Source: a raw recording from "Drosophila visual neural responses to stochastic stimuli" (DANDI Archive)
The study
The authors image neurons of the motion-detection circuit in the optic lobe of living fruit flies by two-photon microscopy while the flies view visual stimuli. They alter ion channel expression in single cell types to ask how the timing of inputs to the direction-selective T4 and T5 cells relates to speed tuning.

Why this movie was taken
It is one of many recordings, from control and manipulated flies, collected to measure the response dynamics of individual cell types; it was not chosen for what it shows and may be uneventful. This female fly carries RNAi against the calcium channel cacophony in Mi4, an inhibitory medulla input to T4. Mi4 neurons express GCaMP6f (one grey panel, brighter when calcium rises). The session used visual stimuli, but what was shown during this clip is not stored. The clip covers 0 to 59.69 s in 195 frames, each averaging 4 raw frames (about 0.31 s at the stated 13 Hz; the file's series header says 3 Hz, taken to be an error). The stored frames appear already motion-corrected, which can leave black margins and jumps. Light smoothing, fixed contrast, enlarged 2x; no bleaching correction. Horizontal stripes or uniform flicker are probably stray stimulus light. Scale not recorded; the picture may be rotated or mirrored.

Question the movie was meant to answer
Does the fluorescence of Mi4 neurons with cacophony RNAi change during the clip, and if so where, when and how fast?

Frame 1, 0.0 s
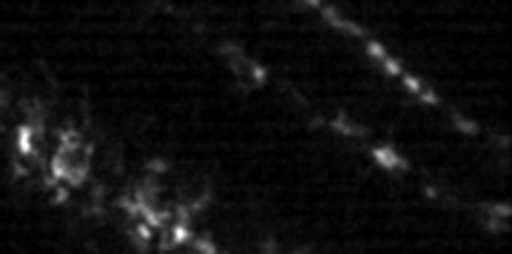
Mi4 neurons are columnar interneurons of the medulla, with roughly one per column. In other studies they respond to light increments (ON) with slow, sustained calcium rises, and they release GABA onto T4 dendrites in the deepest medulla layer, M10. That delayed inhibition, offset in space from the fast excitation by Mi1 and Tm3, is thought to help make T4 direction-selective. Here RNAi targets cacophony, the pore-forming subunit of the main presynaptic calcium channel. Losing it could shrink or reshape calcium entry at Mi4 terminals, although incomplete knockdown or other channels could preserve some. GCaMP6f reports the calcium that remains.

The Mi4 population shows its layered layout in this plane. One row of evenly spaced swellings probably represents neighbouring columns' arbors at one depth, with a sparser row running parallel. Farther away lie irregular, branching clumps, including a ring-like profile that could be neurites around a column or a cell body with a dim nucleus. I can't assign layers with confidence, since orientation and scale are unknown.

GCaMP6f is already visible at this starting level, with some swellings much brighter than others. That unevenness may reflect indicator expression, arbor volume, focal depth or calcium, so a single frame cannot show which Mi4 cells are active.

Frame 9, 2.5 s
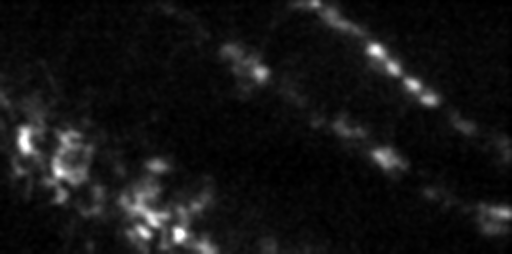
Calcium has probably begun to rise across many Mi4 arbors late in this interval. In the beaded row, four neighbouring swellings stay level or slightly dim until about 1.5 s, edge up at 2.2 s and jump at 2.5 s to roughly one and a half to two times their 1.5 s level. Both ends of the parallel row gain about half as well, and the branching clumps brighten gradually by up to a quarter from about 1 s. The next swelling along the beaded row does the reverse, losing about two fifths of its signal between 1.2 and 2.2 s before partly recovering. Unequal gains and one opposite change argue against a uniform rise in laser or stray light, but a small focal shift could still mimic them, and one bright time point is thin evidence.

The faint stripes are gone by 1.5 s, after which the background flickers unevenly, so the stimulus light probably changed shortly before the rise. Adjacent columns view adjacent points in space, so stimulus position could make some Mi4 cells respond differently from others. If this is calcium, cacophony RNAi has not abolished Mi4 signals; residual channels or incomplete knockdown could carry them.

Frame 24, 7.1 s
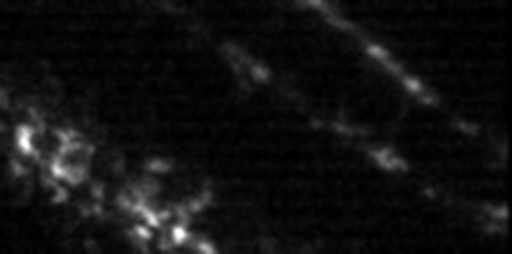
Calcium in the four neighbouring Mi4 arbors probably stayed high for a few seconds and then fell. Their swellings remain bright at 3.1 s, dip at about 4.0 s, recover at 4.9 s, waver at 5.5 to 5.8 s and are clearly dimmer at 7.1 s. This persistence makes the earlier rise more than a single bright time point. GCaMP6f usually decays within about a second, so the slow course would reflect lingering or repeated calcium entry, as expected of sustained Mi4 responses.

The fall is uneven: the second swelling almost merges into the neurite, while the third keeps more signal. The parallel row also dims, but the branching clumps lose only about a tenth, arguing against a uniform light loss or rapid bleaching. A tilt or focal shift could still contribute.

The stripes return at about 6.5 s, shortly after the beads begin to weaken and as the steepest part of the fall starts. They need not mark a brighter display: the background between arbors is no brighter with stripes than without, only steadier. The stray light therefore suggests a change from fluctuating to steady illumination rather than a light step, and Mi4 calcium may be higher while the light fluctuates.

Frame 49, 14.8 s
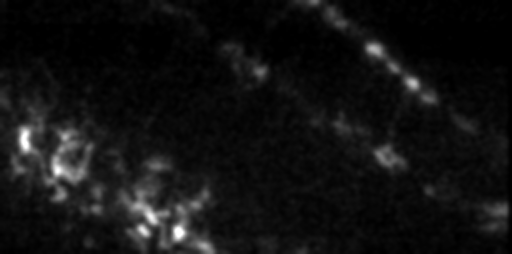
Calcium in the same Mi4 arbors probably fell to a low and then rose again together. The four neighbouring swellings stay low at 8.3 s, partly recover as separate beads at 9.5 s and sink to their lowest at 10.8 to 11.4 s. They climb from 11.7 s and by 12.6 s have gained about half to nearly double. By 14.8 s the second has weakened while the first and third remain bright. The largest arbor in the parallel row follows a similar course, and so does the one beyond the fifth swelling.

The low near 11 s lasts about a second and continues through sharp frames, so blur alone does not explain it. The ring and branching clumps are also at a low then and gain about a quarter by 12.6 s, so the change reaches every Mi4 layer in view. The fifth swelling fades by about a sixth as its four neighbours brighten, as in the first rise. Mi4 cells viewing different points could respond oppositely, but a recurring tilt of the tissue could also produce this pattern.

Stripes persist through about 11.1 s and are gone by 11.4 s, about ten seconds after their first loss. Again the arbors are lowest late in the striped stretch and rise within about a second of its end, which strengthens a possible stimulus link.

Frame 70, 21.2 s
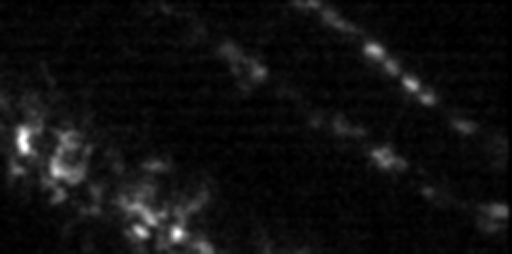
Calcium in the first two beaded Mi4 arbors probably fell over several seconds, after a last partial recovery. All four swellings are dim at 15.1 to 15.7 s and refill by 16.0 to 16.9 s. The first two then lose about two fifths to a half of their signal by 20.3 s and only partly recover by 21.2 s, whereas the third and fourth dip near 20 s and then return fully. Blur deepens the 20.3 s dip, but the first two are already weak in the sharper frames at 19.4 s and still weak at 20.6 s, so blur is not the whole cause.

The stripes return at 16.6 to 16.9 s, just before this decline. The branching clumps and ring lose about a fifth to a quarter of their signal between 16.6 and 18.2 s, and the parallel-row arbor beyond the fifth swelling drops to about half between 16.3 and 17.5 s. The fifth swelling and the large parallel-row arbor instead brighten from 17.2 s. Fluorescence moving both ways at once makes uniform bleaching or laser loss unlikely. This is the second such decline around a return of the stripes, and the fifth swelling again moves opposite to its first two neighbours. Falling calcium in most Mi4 arbors fits, although a stimulus-linked change in depth could do the same.

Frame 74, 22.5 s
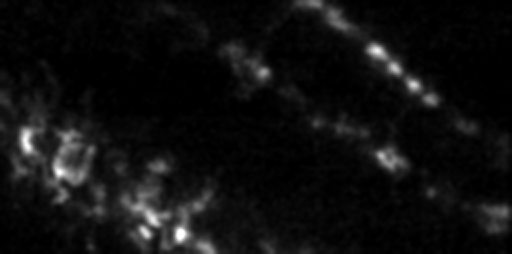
Calcium probably began another rise in the beaded Mi4 arbors. The four neighbouring swellings are dim at 21.5 s. By 22.2 s the first two and the stretch of row beyond them have already gained about a third to two thirds, even though slight tissue movement smears the beads at that moment. The third and fourth, which had not changed clearly, join at 22.5 s as the beads separate. The large arbor in the parallel row brightens and resolves into a small loop, and both ends of that row also gain, while the fifth swelling loses about a quarter between 21.8 and 22.2 s.

The ring sharpens and brightens at 22.5 s, so returning focus probably adds to the last step, but it does not account for the brightening seen while the tissue was smeared. The ring's quick recovery also makes bleaching a poor explanation for its earlier dimming.

The stripes disappear between 21.5 and 21.8 s, just before the brightening and about ten seconds after their previous loss. Three losses at regular intervals, each followed by a rise, point to a repeating stimulus. The background becomes more variable rather than darker, so this need not be an OFF response; fluctuating light may be what drives Mi4.

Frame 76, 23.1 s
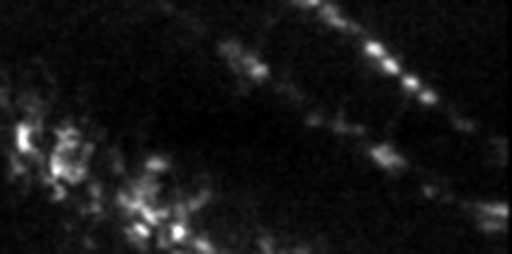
Calcium in the four neighbouring Mi4 arbors probably kept rising. From 22.5 to 23.1 s the second and fourth swellings gain about a third and the first and third about a tenth to a fifth. The stretch beyond the first peaks at 22.8 s. Both ends of the parallel row gain roughly a third, and the branching clumps also brighten. The swellings grow brighter as the ring loses sharpness, so the brightening at 22.5 s was not just one moment of good focus. A climb over about a second suits a Mi4 response better than one brief pulse, but cannot be separated from GCaMP6f's own rise and decay.

The ring changes in a way that calcium alone would not easily produce: its far wall fades and its upper part breaks into short branches, while its brightest edge holds. The loop in the parallel row also fills into a solid patch, and the whole tissue shifts slightly, so a small change in imaging depth probably contributes. The ring's branched, broken outline favours neurites around a column over a cell body, whose cytoplasm should form a smoother rim.

The fifth swelling brightens briefly with the others at 22.8 s and is faint again by 23.1 s, so it is not opposite at every moment.

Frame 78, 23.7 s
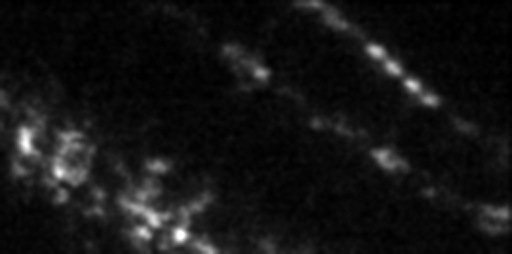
Calcium probably remains raised in the second to fourth beaded Mi4 arbors but is already easing in the first. All four swellings dip by about a fifth to a third at 23.4 s. By 23.7 s the third and fourth are nearly back, the second recovers only slightly, and the first and the stretch beyond it stay well below their 23.1 s level. The outer arbors of the parallel row dip and recover at the same moments, while the ring and clumps hardly change in brightness. A fall and recovery shared by both rows within two time points is too abrupt for ordinary calcium decay and re-entry, so brief movement of these rows out of the plane is more likely. The persistence in most beads fits continued calcium entry, but cannot show whether cacophony loss has altered that entry.

The ring's far wall becomes a thin, nearly continuous strand at 23.4 s, then the whole profile softens and its interior fills in slightly by 23.7 s. The nearby branching clumps soften too, and the tissue shifts slightly, so a small depth change explains this better than local calcium. The more closed outline makes my case for neurites over a cell body less firm, although the branched upper part still favours neurites.

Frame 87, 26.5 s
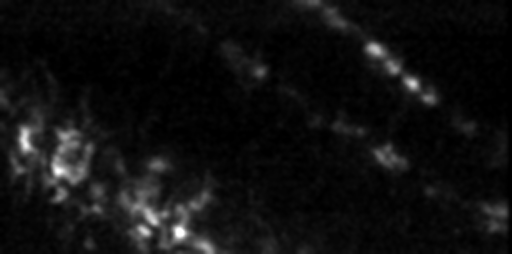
Calcium probably declined slowly in the two rows of Mi4 arbors. In the beaded row, the four neighbouring swellings are bright at 24.0 s and dim by 25.2 s. They stay lower through 25.8 s, when the second and fourth are weakest, then partly recover at 26.5 s. In the parallel row, the arbor farthest from the fifth swelling fades more steadily, and remains dim at 26.5 s even as fine detail elsewhere sharpens.

The ring keeps its bright edge throughout, so uniform bleaching or loss of laser light cannot explain the fall. A decline over about two seconds is slower than GCaMP6f's usual decay after a brief pulse, so it would suggest calcium entry tapering off rather than stopping abruptly. A tilt that moves only these rows out of focus remains possible, and the effect of cacophony loss cannot be judged without controls.

The ring's far wall becomes clearer by 26.5 s without its bright edge changing much, which again fits a small depth change.

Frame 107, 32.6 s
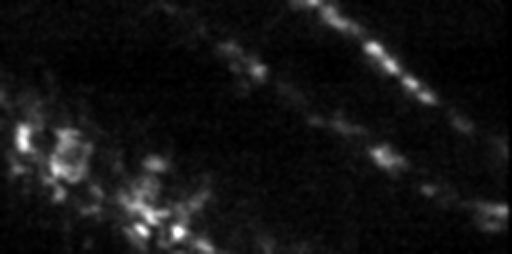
Calcium probably rose sharply in most Mi4 arbors at the end of this interval, after about five quieter seconds. The stripes return at 26.8 s and last until 31.7 s. During that time the parallel-row arbor beyond the fifth swelling loses about a third by 27.4 s, and the branching clumps and ring drift down by up to a fifth. The beads stay uneven, with a brief gain in the third, fourth and large parallel-row arbors near 29 s. The fifth swelling instead climbs steadily, about doubling from 26.5 to 31.7 s.

The stripes are gone at 32.0 s, and the pattern reverses within a second. By 32.6 s the stretch beyond the first swelling has doubled, the first two swellings have gained about a fifth to three quarters, the arbor beyond the fifth has nearly doubled from its low, and the clumps have gained more than a third. The arbor that had been fading recovers too, so bleaching is a poor explanation for its earlier decline. The fifth swelling falls, which supports an opposite response in that column.

This is the fourth rise about ten seconds apart, each soon after stripe loss. Part of it is probably depth change, because the ring's upper part fills in and the beads stretch and merge at 32.6 s.

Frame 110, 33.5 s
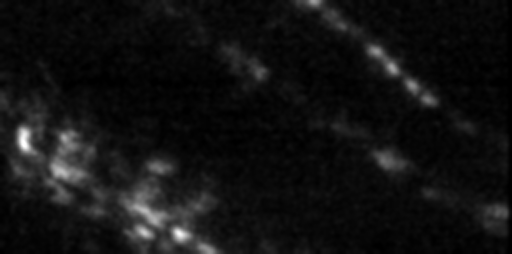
Calcium in the beaded Mi4 arbors probably fell over about 0.6 to 0.9 s, undoing much of the preceding rise. The fourth swelling weakens first, by 32.9 s, while the first two hold. All but perhaps the third are dimmer by 33.2 s, when the ring and branching clumps are still fairly crisp, so the start of the fall is not easily blamed on general blur. This pace is close to GCaMP6f's own decay, so calcium entry could have dropped quickly, unlike the slower decline near 25 s.

The further dimming at 33.5 s is less trustworthy: the ring loses its outline, the clumps smear and the parallel row softens, as tissue movement would cause.

At 32.9 s a very faint strand seems to run from near the third and fourth swellings toward the large arbor in the parallel row. If real, it may be a Mi4 neurite joining arbors in two layers of one column, but it is near the noise.

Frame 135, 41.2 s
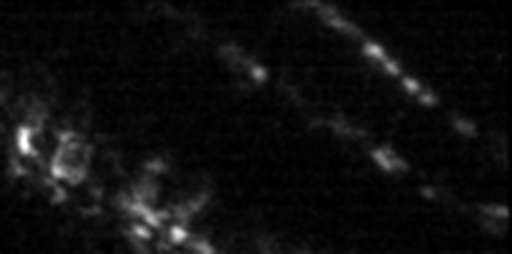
Calcium in the beaded Mi4 arbors shows no sustained new rise over these eight seconds. At 34.2 s both rows rebound within one time point, the beads by about a half, as the ring and branching clumps regain crisp edges. So sudden a recovery means tissue movement caused much of the dimming at 33.5 s. The rebound does not last: by 36.0 s the first, second and fourth swellings are a third to a half lower.

The stripes return by about 37 s. The parallel-row arbor beyond the fifth swelling then loses nearly half of its signal by 41.2 s, and the ring and clumps lose about a fifth. The fifth swelling instead gains more than half, becoming most distinct at 41.2 s, and the first four rise modestly. Opposite change in the fifth swelling and in the arbor beyond it, as in the previous striped stretch, suggests that neighbouring Mi4 cells respond differently to the same stimulus change, although a tilt could also do this. The arbor farthest from the fifth swelling condenses to a bright spot as its surroundings fade, which suggests some depth change.

The ring dims while its bright neighbour holds or brightens slightly, so uniform bleaching is unlikely. Its closed outline keeps a cell body possible, though neurites remain more likely given its earlier branching.

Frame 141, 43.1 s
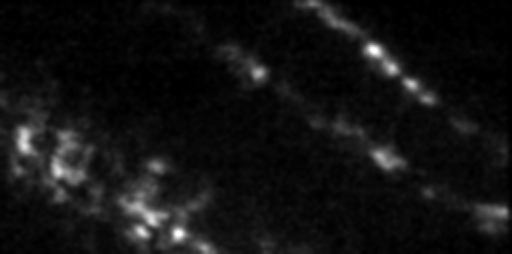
Calcium probably rose again in much of the Mi4 population. The first swelling brightens from about 42.2 to 42.5 s and the second follows, each gaining about half by 43.1 s, while the third and fourth gain only a fifth to a quarter, and late. The arbor beyond the fifth swelling doubles, and the large parallel-row arbor joins at 43.1 s. The fifth swelling, at its brightest at 41.8 s, drops to about half by 42.5 s.

The faint stripes vanish between 41.8 and 42.2 s, just beforehand. Similar brightenings came near 2.5, 12.3, 22.5 and 32.6 s, about ten seconds apart and each soon after stripe loss. That recurrence makes a repeating stimulus very likely, and the fifth swelling has fallen at each stripe loss so far. The background is no darker without stripes but varies more from moment to moment, so the change is probably from steady to fluctuating light rather than an OFF step. A slow ON cell such as Mi4 could gain calcium on average from fluctuating light, but that is a guess. Tissue movement locked to the stimulus could mimic part of the pattern.

The ring's upper part and far wall break into strands and its bright neighbour dims slightly by 43.1 s, so a depth change probably contributes there. The broken outline again favours neurites over a cell body.

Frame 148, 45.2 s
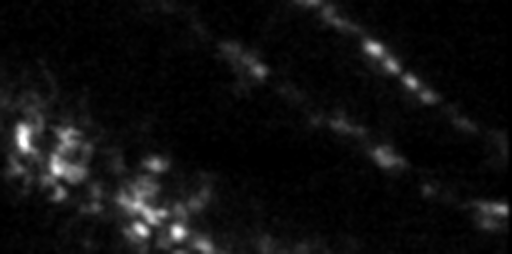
Calcium in the first two beaded Mi4 arbors probably slipped back from its 43.1 s high, losing about a third by 45.2 s, and the third and fourth lost about a fifth to a quarter. The first swelling loses most of its excess by 43.7 s, leaving the four more even, and the large parallel-row arbor fades to little more than half by 45.2 s. The early drop is on the scale of GCaMP6f's decay, so a brief calcium pulse ending would fit. The stripes are still absent, so the response eases before the stimulus light changes back. The remaining signal could be tonic calcium or indicator baseline.

Tissue depth also changed. The ring's far wall sharpens by 43.7 s and fades again by 45.2 s, and the arbor at the fifth swelling's end of the parallel row softens, then regains its streak. At 45.2 s both look closer to their 43.1 s form, yet the first two beads remain dimmer, which modestly favours a real calcium fall over a focal shift. The ring's bright neighbour strengthens meanwhile, so bleaching or lost laser light is unlikely.

The fifth swelling stays faint, with no opposite rise as its neighbours dim.

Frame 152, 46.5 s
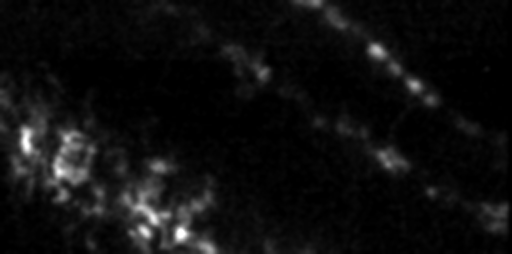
Calcium in the beaded Mi4 arbors shows no clear new response. The first and third swellings dim a little by 45.8 to 46.2 s and recover by 46.5 s, which is within the usual flicker. Only the second declines more steadily and is still weak at 46.5 s. Its calcium may be falling, but a neighbouring layer of tissue moving into view is at least as likely.

The anatomy points to that depth change. At 46.5 s the ring's upper part resolves into separate strands with a cross-link and its far wall stands out, while the parallel-row arbor beyond the fifth swelling loses its bright streak and splits into finer pieces. Such branching inside the ring again favours neurites over a cell body.

A very faint strand reappears between the third and fourth swellings and the large parallel-row arbor, near where I suspected one at 32.9 s. Its return makes a real process more likely, probably a Mi4 neurite linking two layers of a column.

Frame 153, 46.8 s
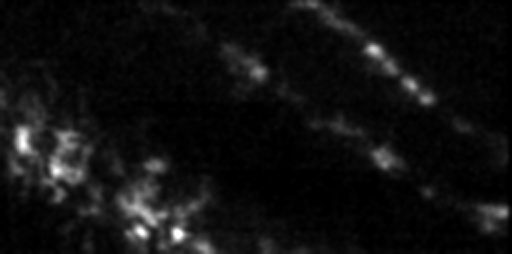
The Mi4 arbors of both rows brighten together within a single time point, more abruptly than slow Mi4 calcium would usually change. In the beaded row the fourth swelling gains about two thirds and the second nearly half, while the first and third gain only slightly. Both ends of the parallel row also gain about half. The ring and branching clumps keep nearly the same total signal, so laser power did not change.

The tissue shifted at the same moment, and probably changed depth. The ring's far wall fades and the fine strands in its upper part blur together, while its brightest edge holds. In the parallel row, the arbor beyond the fifth swelling regains the streak it had just lost, and the large arbor becomes more compact. Because the beads brighten as these structures revert, the second swelling's weakness at 46.5 s was at least partly focal rather than a fall in calcium. One time point cannot exclude a real calcium rise in the fourth.

The faint strand between the rows is less distinct. A thin neurite leaving the plane would do that, but so would noise, so the proposed link between layers stays tentative.

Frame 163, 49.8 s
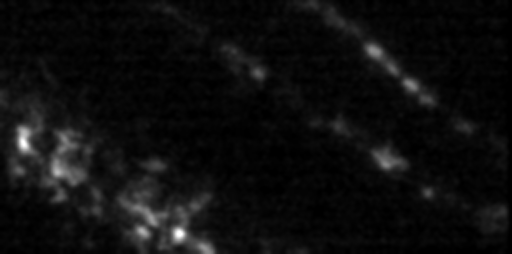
Calcium probably fell across most of the beaded Mi4 row and at both ends of the parallel row, after a brief high. Every arbor brightens further to 47.4 s, the third and fourth swellings most among the beads, with the ring and clumps slightly up as well. The four swellings are already dim by 48.0 to 48.3 s and by 48.9 s have lost about half of their 47.4 s signal, before the first three partly recover. The parallel-row arbor beyond the fifth swelling fades most, to about a third by 49.5 s, losing its streak between 47.7 and 48.9 s. The large arbor and the fifth swelling hold roughly level after 48 s, and the ring and clumps lose about a third more slowly, so uniform bleaching is unlikely. The fifth swelling looks clearer mainly because its neighbours fade. A tilt could still contribute.

The stripes return at about 47.1 s, just before the fall and after about five seconds' absence. With their earlier returns near 6.5, 16.9, 26.8 and 37 s, this points to a stimulus alternating about every five seconds. Since stripes do not mark a brighter background, the fall is better read as Mi4 calcium settling under steadier light than as a response to a light step, but that is a guess.

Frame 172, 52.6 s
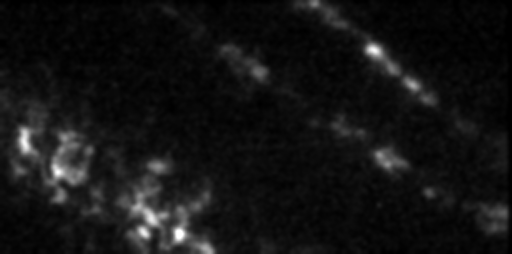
Calcium probably began another rise in part of the beaded Mi4 row, at the time a ten-second cycle would predict. The four swellings are dim at 50.8 to 51.1 s and partly recover by 51.7 s. The first then becomes clearly brightest by 52.3 to 52.6 s, and the stretch beyond it brightens too, while the fourth gains little. The fifth fades and the parallel-row arbor beyond it brightens, as near 42 to 43 s.

The stripes are faint at 51.7 s and gone by 52.3 s, about ten seconds after their previous loss. This strengthens the case for a repeating stimulus, although the beads' partial recovery began before the stripes vanished.

Focus changes still complicate the reading. The ring's outline and the clumps sharpen at 52.6 s, but the first swelling and the far parallel-row arbor are already bright at 52.3 s, when the ring differs little from 51.7 s. That modestly favours calcium, while the repeated fading of the fifth swelling could be either an opposite response or stimulus-locked tilt.

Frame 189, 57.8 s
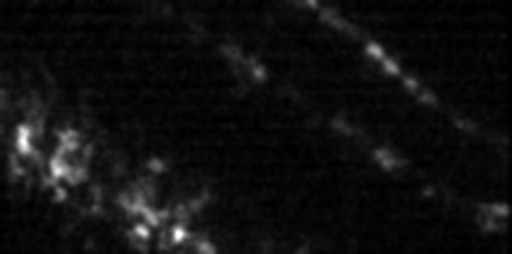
Calcium in the first two beaded Mi4 arbors probably stayed raised in bursts and then fell, completing another cycle. The first swelling is bright at 52.6 s and again at 54.5 s, with weaker moments between. The second peaks at 54.5 s and then flares alone at 56.9 to 57.2 s, to about one and a half times its level just before. Its neighbours barely change and the image is not unusually sharp, so this flare is hard to explain by blur or a general shift and is one of the better candidates for local calcium. The third and fourth stay near their starting level or lower and drift down. All four are dim by 57.8 s, when the third and fourth have fallen by about a third or more from 56.9 s.

The stripes return at about 57.2 s, ten seconds after their previous return and again alongside a fall, which strengthens the case for a repeating stimulus. The fifth swelling, weakest near 53 and 56 s, is clearest by 57.5 to 57.8 s. The ring and clumps soften at 57.8 s, so depth change may add to the dimming. The parallel-row arbor beyond the fifth swelling keeps its streak, unlike in the previous fall.

The thin strand between rows is distinct again at 54.5 s and fainter by 56.0 s, making a real neurite, probably linking two layers, more convincing.

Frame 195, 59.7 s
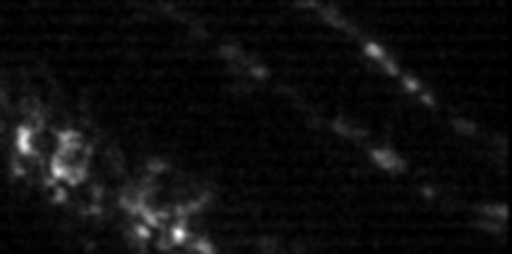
Calcium in the four neighbouring Mi4 arbors probably stayed at the low end of its cycle, with no clear new rise. All four swellings remain subdued from 58.2 s. The second then thins into the neurite by 59.4 to 59.7 s while the third stays distinct. In the parallel row, the large arbor dims slightly and recovers from 59.1 s as the arbor farthest from the fifth swelling fades, so no common calcium change is evident.

The arbor beyond the fifth swelling loses and regains its streak twice, so its persistence at 57.8 s did not meaningfully distinguish this fall from the last. The ring's far wall sharpens at 58.2 s and softens by 59.7 s, showing continued depth changes.

On the roughly ten-second cycle, another rise would fall after the clip ends. Overall, these Mi4 cells probably retain slow, patchy calcium changes despite the RNAi, but stimulus-locked movement remains possible, and without controls the effect of cacophony loss is unknown.

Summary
Mi4 neurons are unicolumnar medulla cells that probably release GABA onto T4 dendrites [PMC5435463]. In other studies their responses are slow and sustained, and their inhibition helps make T4 direction-selective [PMC7069908]. Cacophony is the main channel for synaptic calcium entry in flies [PMC9352347], so RNAi should reduce calcium at Mi4 terminals. GCaMP6f outlines two rows of probable Mi4 arbors plus branching clumps and a ring-like profile. A control fly shows the same three tiers.

The stray light alternates regularly, about five seconds with stripes and five without (period about 10.15 s). Stripes vanish near 1.5, 11.4, 21.8, 32.0, 42.2 and 52.0 s. The background has the same average with and without stripes, but fluctuates about three times more without them. The same alternation appears in the other flies examined, controls included, so it belongs to the recording protocol.

Within about a second of each stripe loss, most Mi4 arbors brightened; after the stripes returned, many dimmed over one to three seconds. The fifth swelling did the reverse.

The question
Yes, fluorescence changes. After stripe loss the second swelling rose in all six cycles (about 20 to 130%) and the first in five. The parallel-row arbor beyond the fifth swelling rose each time (about 20 to 105%), as did the ring and clumps (about 12 to 27%). The third and fourth swellings responded strongly in the first three cycles and weakly afterwards. Rises took roughly 0.3 to 1 s. Falls were less regular: clear near 7, 48 and 58 s, and often begun before the stripes returned. The third, fourth and fifth swellings ended the clip about 30% dimmer than in comparable striped stretches at the start, while the ring did not, so uniform bleaching is not the cause.

Depth and blur cause some single-frame changes (20.3, 23.4, 33.5 to 34.2 and 46.8 s). However, sharpness and lateral position showed no consistent change with the stimulus, and the shape of the large parallel-row arbor did not follow it. Calcium is therefore the more likely cause of the repeating changes, but a small stimulus-locked depth change cannot be excluded. Other clips, from RNAi and control flies, showed no consistent response to the alternation. They differ in plane and signal, so the effect of cacophony loss cannot be judged here.

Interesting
1. Mi4 fluorescence is higher while the stray light fluctuates than while it is steady. Because the average background is unchanged, this need not be an OFF response. Sustained ON cells might gain calcium on average during fluctuating light. Confidence is moderate in the link to the stimulus and low on the mechanism. Test with logged stimuli, a calcium-insensitive red marker in the same cells, and several contrasts in control and RNAi flies.

2. The fifth swelling fell by about 15 to 35% after all six stripe losses and rose after all six returns, opposite to most arbors. Its column may see a different part of the stimulus or receive surround suppression, or tilt may move it out of focus. Confidence is high in the pattern and low in the cause. Test by mapping each arbor's receptive field with volumetric imaging.

3. The second swelling flared alone near 57 s while its neighbours stayed level, a good candidate for calcium in one column. Confidence is moderate; a red reference marker would test it.

4. The faint strand between the rows is clear when the whole clip is averaged, and similar threads join the same two tiers in a control fly. It is very probably a real Mi4 neurite linking two layers of a column. Ring-like outlines also occur in the control's outer tier, favouring neurites over a cell body. Single-cell labelling with a z-stack would confirm both.

